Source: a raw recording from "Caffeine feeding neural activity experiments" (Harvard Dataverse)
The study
Five starved, tethered adult female Drosophila were imaged in 4-min trials before, during and after drinking sucrose alone (one fly) or sucrose with 8 mg/ml (one fly) or 40 mg/ml caffeine (three flies), to follow axon activity between brain and nerve cord. Trials of one fly are repeated measures.

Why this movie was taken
It is an unfed baseline of the low-caffeine fly, starved 21-23 h, on an air-supported ball, starting 17 min before its feeding trial; no stimulus is given. All neurons express GCaMP6f (calcium) and tdTomato (anatomy). Top left: two-photon cross-section of the cervical connective, GCaMP green, tdTomato magenta, not motion-corrected; dorsal up (inferred), 0.48 µm/px across. Axons appear as ellipses; the paired giant fibres lie at the dorsal midline. Top right: motion-corrected GCaMP dF/F (black 0 or less, blue 40%, red 100%, orange 200%, yellow 300%, white 400% or more), relative to this trial's dim frames; residual motion can mimic signal, mainly at edges. Bottom: synchronised side view, head right, scale unknown. 243 frames, 0.986 s each, 0-239.5 s; both views are time-averaged, so single steps are not resolved.

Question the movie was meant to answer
What do connective activity and the fly's behaviour look like before feeding, and do they change together?

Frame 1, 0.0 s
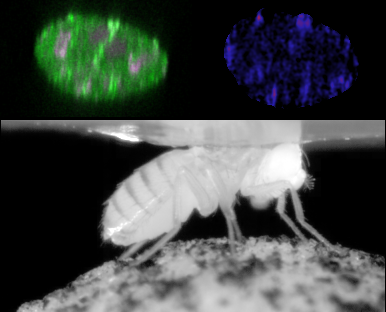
The cervical connective is the fly's neck cable. Descending axons carry commands from the brain to leg, wing and abdominal circuits in the nerve cord, while ascending axons return signals about posture, movement and gut or body state. Spikes open voltage-gated calcium channels, so GCaMP6f brightens in active axons, though it lags and smooths the firing; tdTomato reports anatomy. Here the cable is cut across, and the two large, GCaMP-poor profiles near the dorsal midline are the giant fibres, the escape axons, whose dimness need not mean silence, since a wide axon's calcium and indicator signals can differ from those of its thin neighbours. The trial asks which axons are active, and whether they follow behaviour, in a hungry fly before any sugar or caffeine. Starvation is known to promote foraging-like walking in flies.

At this moment the fly is standing quietly. The visible legs are planted on the ball and, like the ball's texture, look sharp despite time-averaging, so there is little sustained movement. The connective matches this: most axons sit near baseline, with modest dF/F in a dorsal midline cluster and a few dorsal and ventral spots. These could be postural or tonic traffic, but the isolated edge spot may be residual motion.

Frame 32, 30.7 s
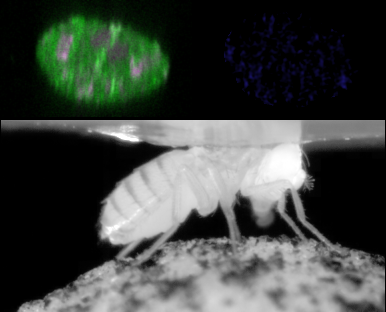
The fly's cervical connective settles further toward baseline while the fly stays planted. The weak, widespread dF/F seen at the start has mostly faded by about 5 s, including the dorsal midline cluster, and little rises above the noise by 30.7 s. That early signal may have been calcium clearing after activity before the trial, though bleaching or a settling recording could also lower it. One narrow dorsal axon flashes at 2.0 s. A dorsal rim spot and a dorsolateral spot on the opposite side then brighten together around 14-16 s, to roughly 80-100%, and flicker more weakly around 19-25 s. Matching bright profiles in the GCaMP image favour a few briefly active axons, but edge motion is not excluded.

The clearest behavioural change is in the proboscis, which hangs lower beneath the head by 5 s, varies, and is furthest out at 30.7 s. Its motor neurons are known to lie in the brain's subesophageal zone, so it can move without descending traffic through the neck. Ascending neurons that report bouts of proboscis extension are known in other flies (PMC10076225), so a quiet connective was not guaranteed. Hunger may promote this unprompted extension, but resting flies also do it. The middle legs and abdomen shift slightly, without walking.

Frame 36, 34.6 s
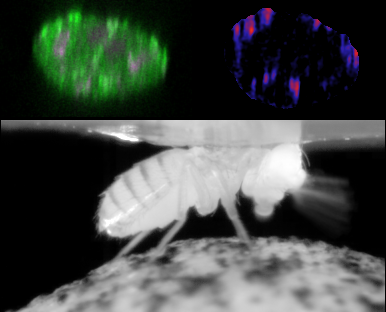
The fly switches from standing to rapid foreleg movement, and a specific set of connective axons becomes active with it. Faint leg blur appears ahead of the head at 31.7 s; from 32.7 s the forelegs are off the ball and sweep in front of the head, while the middle and hind legs stay planted and drift slightly with the ball. This is probably grooming, either front-leg rubbing or head cleaning, but reaching into the air is not excluded.

GCaMP dF/F rises at 32.7 s in dorsolateral and opposite lateral axons, and by 33.6 s stands out in two ventral clusters, reaching about 100%, while much of the core stays near baseline. The connective is rolled by about 15° in this view, so the dorsolateral and opposite lateral axons lie near mirror positions and the two ventral clusters are mirror partners: probably two bilateral populations. Recordings of descending neurons alone found head-grooming axons in a similar lateral pair and medial-ventral pair (PMC9605690), so descending drive is plausible here, although ascending leg feedback could sit nearby. The ventral clusters, which tdTomato does not follow, are hard to dismiss as motion; the rim signals are less certain because the connective also shifts. Movement blur precedes calcium by about one frame, but indicator lag prevents inferring cause.

The proboscis extends furthest around 31.7-32.7 s, with the connective still quiet at 31.7 s, then partly retracts as foreleg movement continues.

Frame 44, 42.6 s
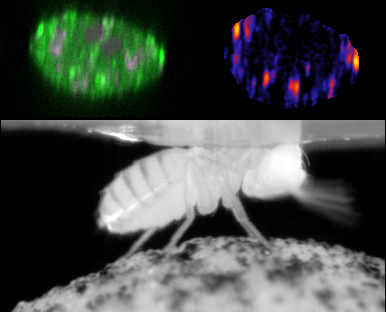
The fly makes a second bout of rapid foreleg movement, and largely the same axons are recruited again. By 37.6 s the forelegs have dropped toward the ball and blur less, while dF/F falls almost to baseline. At 38.6 s they are raised and sweeping again; signal returns, and by 42.6 s ventral clusters reach about 200% and lateral axons on both sides about 300%. Compact bright profiles in the GCaMP image make these lateral signals more convincing as calcium than earlier. The repeated coupling favours axons tied to foreleg action, probably rubbing, but not whether they carry command or feedback. One dorsal spot peaks at 35.6 s and stays weaker in the second bout, so it probably belongs to another population.

The proboscis extends again by 35.6 s, reaches furthest near 38.6 s and is retracted by 42.6 s. It is out while the connective is quiet and in when these axons are strongest, so their activity does not track extension. The ball blurs at 41.6 s as the standing legs shift, perhaps a postural adjustment adding to the late signal.

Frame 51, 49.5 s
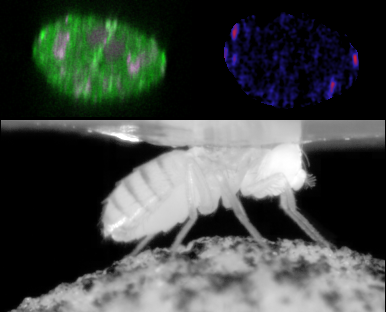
The fly ends its second foreleg bout, and the connective axons recruited with it quieten at different rates. The forelegs reach the ball by 44.5 s and are sharply planted at 45.5 s. The ventral clusters fall from about 150-200% at 43.5 s to below 50% by 45.5 s, whereas the outermost lateral axons stay above 100%. The lateral axons may keep firing, perhaps carrying postural feedback, or may clear calcium more slowly from their higher peak; their position at the rim also leaves motion possible.

A different event follows at 47.5 s: a foreleg swings low with at least one still planted, and the ball is displaced beneath the standing legs. Lateral and ventrolateral axons rise again, and a small central group appears for the first time, near 100%, while the two strong ventral clusters stay quiet. Low swinging with ball movement therefore recruits a different mix from raised sweeping, perhaps because the fly is stepping or pushing rather than grooming, although a short burst could be too weak to show in the ventral clusters. By 49.5 s the fly stands again and only faint lateral signal remains.

The proboscis extends at 44.5-45.5 s as the axons quieten, and is back in by 47.5 s, again dissociated from them.

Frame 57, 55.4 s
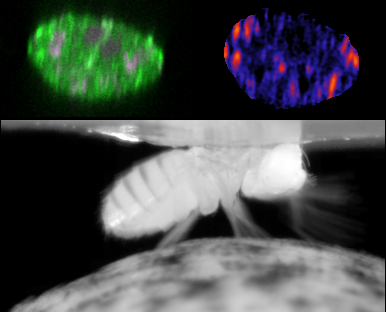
The fly goes from standing to low foreleg swings and then to movement of all the visible legs, probably the start of walking or a struggle against the tether, and the connective activates more broadly. While it stands, residual lateral calcium fades almost to baseline by 51.5 s. The slow-clearing axons therefore do not fire strongly just because the legs are planted, which weakens the tonic-posture explanation.

At 52.5 s the forelegs swing low, the ball slips, and lateral and ventrolateral axons rise with the small central spot seen at 47.5 s. The swings and ball movement continue at 53.4 s; by 54.4 s the ball has slowed and the central spot has faded, although the forelegs still swing and lateral signal persists. The main ventral clusters stay dark throughout these low swings, which therefore look more like stepping or pushing than grooming. At 55.4 s legs and ball blur together, the lateral groups reach about 150-200%, and the central spot returns with weaker ventral signals. The central axons may thus follow whole-body stepping, since ball slip under raised foreleg sweeping at 32.7 s and 41.6 s did not engage them. Bright profiles in the GCaMP image support real calcium, but the connective also shifts, so rim values are less certain.

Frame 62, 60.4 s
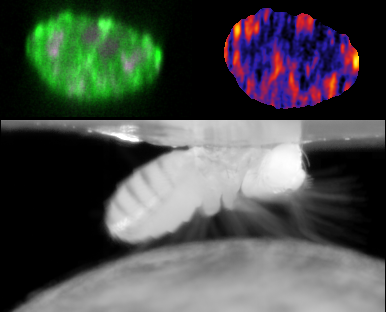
The fly keeps all its visible legs moving, and connective axons join and leave in sequence. Leg blur persists and the ball's texture smears almost completely, so it is driving the ball continuously, probably by walking, although gait and direction are unresolved and struggling remains possible.

Lateral axons stay active throughout. The central group strengthens to about 200% by 58.4 s, then falls to about half by 60.4 s even though the ball is then most smeared. It therefore does not simply report ball speed; it may mark the early phase of stepping, or adapt. As it declines, ventral axons brighten more widely, and a dorsal midline cluster beside the giant fibres rises at 59.4 s, passing 100% by 60.4 s. The central and dorsal midline signals far exceed any tdTomato change, so they are probably calcium, whereas tdTomato also brightens at the outermost lateral axon and motion may inflate it. Starting about 4 s after the all-leg movement, the midline cluster probably reflects another feature, such as rising vigour, or calcium building slowly. The abdomen lowers at 60.4 s, so abdominal posture is another candidate, but the cluster brightens slightly earlier. Dorsal rim and opposite dorsolateral axons also brighten around 58-60 s. The giant fibres stay dim, which does not exclude spikes.

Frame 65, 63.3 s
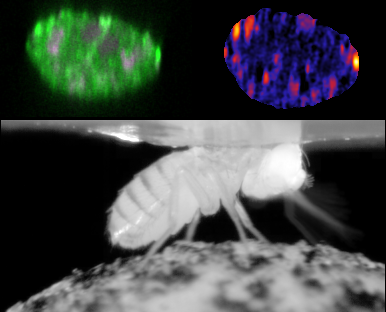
The fly stops driving the ball but keeps its forelegs moving, and its connective groups quieten at different times. The hind and middle legs come into focus between 61.4 and 63.3 s and end planted, and the ball's texture sharpens as it slows, while foreleg blur persists and only weakens in the last frame. The central group was already falling while the ball was moving fastest and now drops from about 100% almost to baseline. It is thus tied to whole-body stepping but strongest early in it, so adaptation or a role in starting movement fits better than a readout of speed. The broad ventral signal shrinks to a few spots, and the two main ventral clusters stay near 100%, as expected if they follow foreleg action. The dorsolateral and opposite lateral axons stay at about 150-350%, though slow calcium clearance and rim motion could contribute.

The dorsal midline cluster fades later than the central group, still about 100% at 62.3 s and weaker at 63.3 s. The abdomen stays low, even slightly lower, as it fades, so these axons probably do not simply hold abdominal posture; a lingering response to vigorous walking fits better. Whether any of these axons carry commands or feedback remains unresolved.

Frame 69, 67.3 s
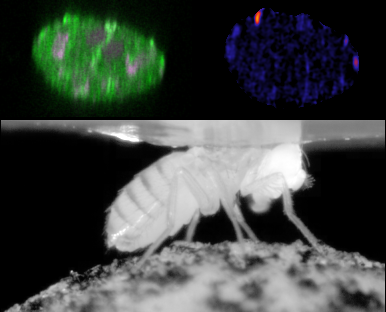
The fly returns to quiet standing, and its movement-linked axons quieten at different speeds. The forelegs are planted by 64.3 s and all visible legs then stay nearly still. The ventral clusters drop close to baseline within two frames, while the dorsal midline cluster fades more gradually. The outermost lateral axon declines from about 350% to about 80% by 67.3 s, and the outer dorsolateral axon fades in step. This repeats the 44-51 s pattern and favours slow calcium clearance or tapering firing, although the connective is still settling back and could add some rim motion.

One narrow dorsal axon does the opposite, rising from 65.3 s to about 200% with a matching bright GCaMP profile. It needs no leg movement. It lies beside the dorsal rim axons that peaked at 35.6 s, which stay dim now, so it probably marks a separate population; it also brightened with the walking around 58-60 s. The proboscis, retracted at 63.3 s, is lowered by 64.3 s and still out at 67.3 s, but one coincidence cannot tie this axon to proboscis or internal state.

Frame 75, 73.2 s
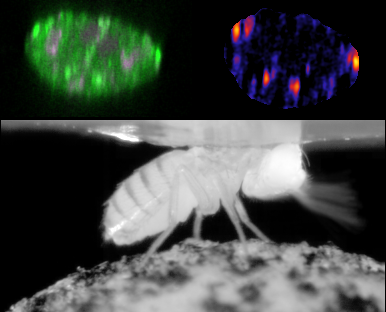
The fly moves from partial foreleg movement into a third sustained bout, probably grooming, and its foreleg-linked axons are recruited in stages. At 68.3-69.3 s one foreleg sweeps while another still reaches toward the ball, and only weak lateral signal appears. Once both are raised at 70.3 s, the dorsolateral and lateral axons reach about 100%. The ventral clusters barely rise then, but climb to about 150-200% by 73.2 s. This strengthens their link to sustained sweeping, though slow calcium build-up could also produce the delay. The central group stays quiet while the other legs stand on a nearly still ball, again favouring a whole-body movement role.

The proboscis partly retracts at 68.3 s, reaches far out at 70.3-71.3 s as the sweep begins, and is in by 73.2 s, while the ventral signal keeps rising. The narrow dorsal axon drops at 68.3 s and stays weak at full extension, so it does not report extension. Far extension also opened or accompanied the bouts at 32.7 s and 38.6 s, which suggests that the fly pairs it with the first phase of grooming.

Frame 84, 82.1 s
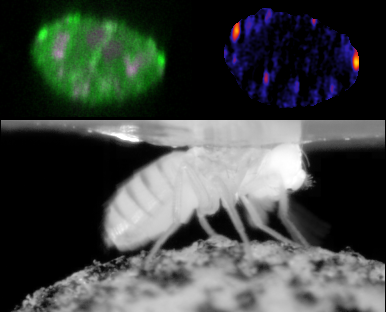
The fly sustains foreleg sweeping, probably grooming, for most of this interval, and the same axons stay active until the forelegs return to the ball. Activity is not steady, however. The lateral axons fall from about 300% to 200% and the ventral clusters from about 150-200% to below 100% at 77.2-78.2 s, then both recover by 80.2 s while sweeping continues. The dip coincides with far proboscis extension at 76.2-77.2 s, whose blur shows several positions, and the rise with its retraction. The ventral clusters were likewise weak when the proboscis was far out at 38.6 s and 70.3 s, so the bout may alternate between two grooming actions, only one of which drives these axons strongly. Adaptation alone would not explain the recovery. The middle legs shift and the ball slips at 75-77 s, but the central group stays quiet, so ball motion alone does not drive it.

By 82.1 s foreleg blur is faint and planted legs are visible. The ventral clusters fall and are near baseline a second later, and the inner dorsolateral axon drops with them while its outer neighbour stays at about 200%. The dorsolateral axons are therefore not one group: at least two response types lie side by side.

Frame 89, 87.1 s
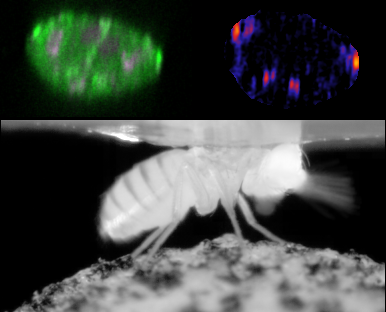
The fly stands for about two seconds and then starts a fourth foreleg bout, again probably grooming, and its foreleg-linked axons repeat their staged recruitment. While the forelegs are planted at 83.1-84.1 s, the outer lateral axons shrink but stay at about 100-200%, consistent with slow clearance or tapering firing. Sweeping is vigorous by 85.1 s, when the dorsolateral pair is already rising but the ventral clusters remain dark. The clusters emerge at 86.1 s and reach about 100% at 87.1 s, so their late entry is becoming a repeatable feature, whether from slow calcium build-up or a different role in the bout.

A hind leg, probably the far one, is replaced further back between 84.1 and 85.1 s, perhaps bracing the body for sweeping. The central group stays quiet, so one postural step does not visibly engage it.

The proboscis hangs out at 84.1 s, reaches furthest at 85.1 s as sweeping begins, and is mostly retracted by 87.1 s as the ventral clusters rise. This repeats the order seen in the third bout and again suggests an opening phase of grooming with the proboscis out. The dorsal rim spot flashes mainly at 83.1 s, so it does not track sustained extension.

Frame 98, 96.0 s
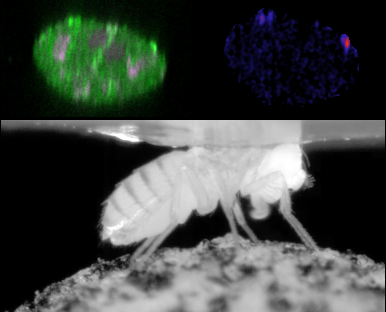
The fly ends its fourth foreleg bout and stands with its proboscis out, while its axon activity shifts to a different, smaller set. At 89.1 s the sweeping forelegs are already lowering and the foreleg-linked axons are still strong. By 90.1 s the legs are planted and the ventral clusters have collapsed to near baseline. The outer lateral axons fade more slowly and are almost gone by 93.0 s, supporting slow clearance or tapering firing.

As they fade, a dorsal rim pair rises weakly to about 50%, and a dorsolateral spot opposite the fading dorsolateral axons reaches about 90% at 93.0 s. Matching bright GCaMP profiles favour real calcium. These are the positions that brightened together at 14-16 s. The dorsolateral spot dims at 95.0 s and returns to about 100% at 96.0 s, although the proboscis stays out throughout, so it does not simply report extension; gut, internal-state or unseen movement signals are possible.

A middle leg is replaced further back between 95.0 and 96.0 s. The central group again stays quiet, so its proposed link to whole-body stepping survives another single step.

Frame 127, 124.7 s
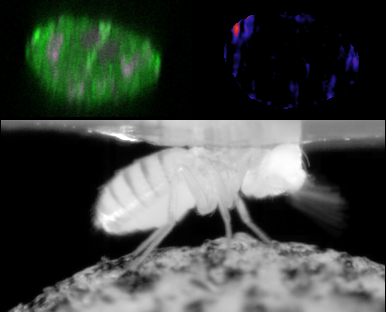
The fly spends most of this interval standing with its proboscis out, while one small set of axons switches on and off and the rest stay near baseline. The dorsal rim pair and the opposite dorsolateral spot reach about 100% at 100.9 s, are silent by 104.9 s, rise together again to about 120-150% at 109.9 s and are nearly silent at 113.8-119.8 s. They brighten together at roughly mirror positions about the midline, with bright GCaMP profiles on both sides, so they are probably a bilateral population. The narrow dorsal axon beside the rim peaks alone at 102.9 s, so it is separate. Since the proboscis is out in both states, the set does not encode extension alone. Ascending neurons that report rest, or that integrate proboscis extensions over tens of seconds, are known in other flies (PMC10076225); those, internal-state, gut or unseen movement signals remain possible. Small hind- and middle-leg adjustments do not recruit the foreleg set.

The dorsal rim flashes once more at 121.7 s. At 122.7 s the forelegs start sweeping with the proboscis far out, as in earlier bouts, and by 124.7 s the proboscis is retracted and the abdomen raised. The dorsolateral pair then reaches about 100%, with weaker opposite lateral and ventral signals, while the bilateral set is dark, so it is distinct from foreleg axons. Connective movement makes the faint rim signals uncertain.

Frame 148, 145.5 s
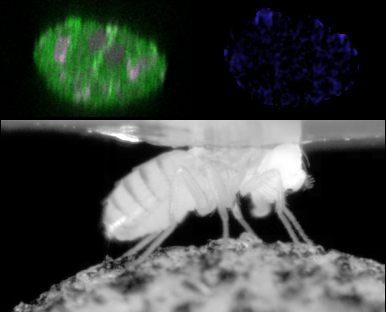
The fly finishes its foreleg bout, again probably grooming, and returns to standing with its proboscis out, while the axon activity hands over from the foreleg set to the intermittent resting set. At 127.7-128.7 s the forelegs sweep with the proboscis far out; the outer dorsolateral axon reaches about 200%, its inner neighbour and the opposite lateral axon about 100%, and a ventral cluster joins late, as in earlier bouts. By 131.6 s the forelegs are planted and only weak lateral signal remains; it is gone by 133.6 s. The outer dorsolateral axon falls from about 150% at 129.6 s to near zero in three frames, almost in step with its inner neighbour, so it can clear calcium fast. That favours continued firing over slow clearance after the earlier, stronger bouts, though larger calcium loads could also clear more slowly.

The dorsal rim axons and the opposite dorsolateral spot rise together to about 80-120% at 139.5 s, with bright GCaMP profiles on both sides, although the proboscis was already out at 131.6 s. The dorsolateral spot briefly outlasts its partner at 142.5 s. The narrow dorsal axon fires alone at 144.5 s. A slow internal or gut signal in the resting set remains a guess.

A far middle leg shifts at 134.6 s, and by 145.5 s the hind legs separate and the abdomen shortens, without clear axon recruitment. The faint speckle across the core is probably noise.

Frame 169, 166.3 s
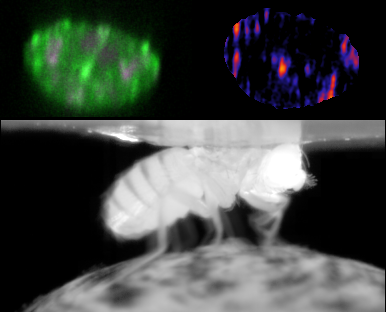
The fly stays planted with its proboscis out until 164.3 s, then sets all its visible legs moving from 165.3 s, probably walking or struggling, and its connective hands over from the resting set to the movement set. While it stands, the dorsal rim pair and opposite dorsolateral axons are stronger at 152.4 s, weak at 159.3 s and strong again at 162.3 s, rising and falling together, as expected of a bilateral population. The abdomen lengthens by 152.4 s and stays long through the dip, so neither it nor the proboscis explains the switching alone. The opposite dorsolateral axons are still near 100% at 166.3 s, so this set is not switched off the moment movement starts.

The central group leads: it reaches about 75% in the first moving frame, when the lateral axons have barely risen, and about 200% at 166.3 s, matching a bright GCaMP profile, as legs and ball blur. Its link to whole-body movement, strongest at the start, now spans separate episodes. Lateral and ventrolateral axons follow, reaching about 100-170%. The dorsal midline cluster is nearly dark, as it was early in the previous episode, so it is not needed for all-leg movement. The connective has shifted, leaving the rim and ventrolateral streaks less certain.

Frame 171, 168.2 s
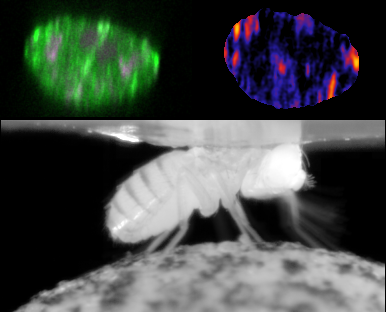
The fly's stepping slows for a moment while its forelegs swing low ahead of it, and the connective changes emphasis. At 167.3 s leg blur shows several positions, with foreleg swinging already faintly visible. By 168.2 s the middle and hind legs look mostly planted, but faint leg blur and the still-smeared ball show that movement has not stopped. The central group holds near 200% at 167.3 s, then falls to about 100%, again strongest early in whole-body movement. Meanwhile the inner dorsolateral axon joins its outer neighbour, and the outer dorsolateral and opposite lateral axons reach about 250%. The two main ventral clusters stay near or below 50%, unlike in the raised foreleg bouts, so these low swings are more likely steps or pushes on the ball than grooming; tethered flies are known to push the treadmill (PMC10076225).

The dorsal midline cluster beside the giant fibres emerges at 168.2 s, to about 70%, with a bright GCaMP profile. It rises about 3 s into the movement while the central group declines, so the two groups follow different phases. A delayed response is possible, as is a change in abdominal posture, since the front of the abdomen drops slightly in the same frame. The faint, diffuse rise across the core could be residual motion.

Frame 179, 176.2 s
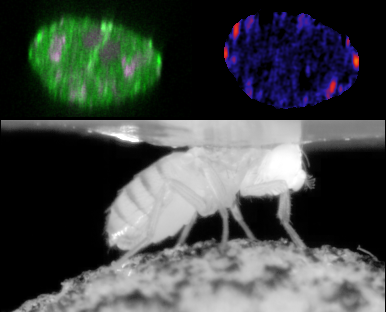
The fly keeps stepping with low foreleg swings until about 174 s, then settles into standing as its movement-linked axons quieten. A middle leg swings at 169.2 s, and several leg positions and a smeared ball at 171.2 s show continued stepping. The dorsal midline cluster peaks just above 100% at about 170.2 s, roughly 5 s after the movement began and while it is vigorous, which keeps a link to sustained movement possible. The main ventral clusters never rise strongly, which again separates these low swings from the raised foreleg bouts.

The central group stays at about 60-110% through 173.2 s, well below its level at onset although the ball now blurs more, and is weak at 175.2 s while the ball still slides. It therefore does not report ball motion alone; movement onset, stepping pattern or adaptation could matter.

By 176.2 s all visible legs are planted, with a hind leg set further back and the proboscis retracted. The dorsal midline cluster has faded to about 50% and the inner dorsolateral axon has dimmed, while the outer lateral axons and a ventrolateral spot remain near 100-150%, again consistent with slow calcium clearance or tapering firing.

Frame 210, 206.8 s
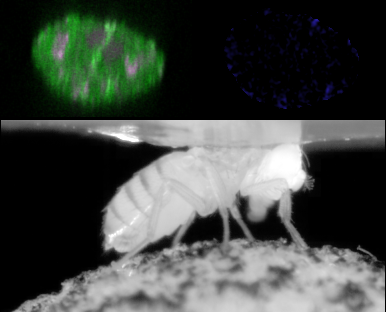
The fly stands while its connective goes from fading movement activity to bursts in the resting set, then near silence. The visible legs stay planted in the same places. By 181.1 s the outer lateral and ventrolateral axons are back near baseline, so their signal at 176.2 s was not a sustained response to this stance, consistent with slow clearance or tapering firing.

The proboscis stays in until 179.1 s and is out at 180.1 s. From 181.1 s the dorsal rim and then the opposite dorsolateral axons brighten together, to about 120-140% by 184-185 s, with bright GCaMP profiles on both sides, and are dark by about 191 s. Both return at 193-200 s, the rim to about 80% and its partner to about 60%, so the two sides stay coupled with unequal strength. The narrow dorsal axon fires separately at 196.9 s. The burst so soon after extension raises a proboscis link again, but the proboscis also stays out while the set falls silent.

The proboscis pulls in around 202-206 s, as the set goes quiet, and hangs further out again by 206.8 s over a silent connective, fitting control within the brain. Ascending feedback about the proboscis, or a slow internal-state or gut signal, remains a guess, and bleaching could deepen the late dimness.

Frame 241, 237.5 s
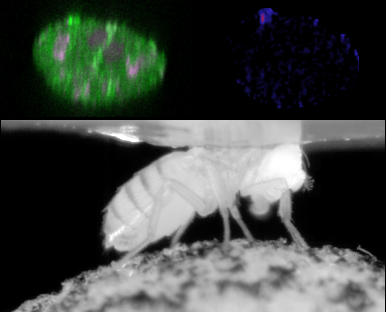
The fly keeps standing to near the end of the trial with its proboscis mostly out, and its connective stays close to baseline apart from a few dorsal axons. The legs remain planted in the same places, and the foreleg, central and dorsal midline groups stay dark, consistent with their link to movement.

The narrow dorsal axon reaches about 100% at 221.7-222.7 s while the neighbouring dorsal rim axons stay near baseline, so this is again the separate unit, although its thin, edge-bound signal leaves residual motion possible. The dorsal rim and opposite dorsolateral axons flicker weakly together at 225.6 s. The rim then rises to about 80% at 236.5-237.5 s, with a compact bright GCaMP profile, showing that bleaching has not abolished responses there; its partner shows only a trace, so one side can lead.

The proboscis varies in reach and blurs at times, probably from repeated small extensions, yet the resting set is silent through much of this, so its movement does not explain the firing. Before feeding, then, this fly's connective broadly follows leg behaviour, while the resting set varies without a visible cause, possibly from internal state.

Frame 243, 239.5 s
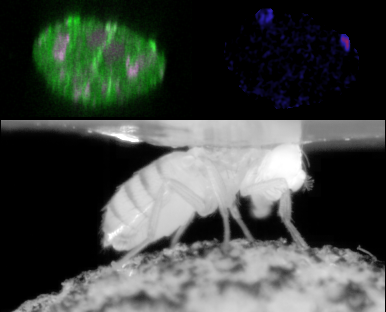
The resting set fires once more as the trial ends, now on both sides, while the fly stands with planted legs and its proboscis out. The dorsal rim axons, already raised for two seconds, reach about 90% at 238.5 s, just as the opposite dorsolateral axons jump from a trace to about 140%, with a compact bright GCaMP profile. By 239.5 s the rim is near 40% and the dorsolateral axons near 70%. Over all standing frames of the trial the two sides rise and fall together closely (correlation 0.8, no lag at one-second sampling), so they probably share an input, though not always with equal strength. The thin strip along the lateral edge could be residual motion.

Such a quick fall suggests a brief burst and shows that the indicator itself need not clear slowly, which slightly favours tapering firing in the slow outer lateral axons, although axons can differ in calcium clearance.

No leg or clear proboscis change accompanies the burst. This baseline thus already contains activity without visible behaviour, so similar events after feeding could not be credited to caffeine on that basis alone.

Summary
The cervical connective is a two-way cable: descending axons carry commands to the nerve cord and ascending axons return body signals. GCaMP6f reports their calcium, which lags firing. In this hungry fly, separate axon groups follow separate actions. The fly stood quietly at first, and weak early dF/F faded by about 5 s. From 32.7 s it made repeated raised foreleg bouts, probably rubbing or head cleaning, until about 130 s. These recruited two near-mirror pairs, outer lateral axons and, later in several bouts, ventral clusters. The proboscis reached furthest in or at the start of these bouts, when the ventral clusters were weak. After replanting, ventral clusters quietened faster than outer lateral axons (82.1 s). All-leg movement, probably walking or struggling, around 55-62 s and 165-175 s engaged a central group that peaked early and declined while the ball still moved, then dorsal midline axons. A dorsal rim and opposite dorsolateral pair fired on and off during standing, including at 239.5 s. The legs stayed planted from 176.2 s, with movement-linked axons near baseline from 181.1 s.

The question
Partly answered. Before feeding, this fly alternates long standing with foreleg bouts and two all-leg episodes, and connective activity broadly changes with leg behaviour. Standing frames are mostly dark apart from the resting set (239.5 s), raised sweeping engages lateral and ventral pairs, and low swings or stepping that move the ball add the central group (47.5, 55.4 and 166.3 s). The match is incomplete: outer lateral signal outlasts sweeping (82.1 s), the resting set fires without visible behaviour and also during some movement (58-60 s), and the proboscis often moves over a quiet connective. Frame-by-frame timing cannot separate command from feedback. The ventral, central and midline signals have no matching tdTomato change, but the outer lateral rim partly does, so motion may inflate it. One trial of one fly describes its baseline but shows no caffeine effect.

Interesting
1. The dorsal rim and opposite dorsolateral axons fire together (correlation 0.8 in standing frames), so I am fairly confident they share an input, but not what it reports. Ascending neurons for rest and for trains of proboscis extension are known (PMC10076225); gut or internal state is a guess. A narrow neighbouring dorsal axon fires largely independently. Test: label candidate ascending and descending neurons separately, and image them with gut and unseen body movements filmed.

2. The foreleg-linked lateral and ventral pairs resemble the lateral and medial-ventral descending pairs active in head grooming in other flies (PMC9605690). The match is by position only. The outer lateral axons outlast strong bouts but fell within three seconds after the weaker bout at 130 s, which favours continued firing over slow clearance. Test: label those descending neurons, film the head closely, and record their voltage.

3. The central group peaks within about 3 s of all-leg movement and then declines, while dorsal midline axons rise as it falls. One may mark movement onset and the other its persistence, vigour or abdominal posture. Confidence is low, with two episodes. Test: relate both signals to ball speed, leg and abdomen tracking across many bouts.

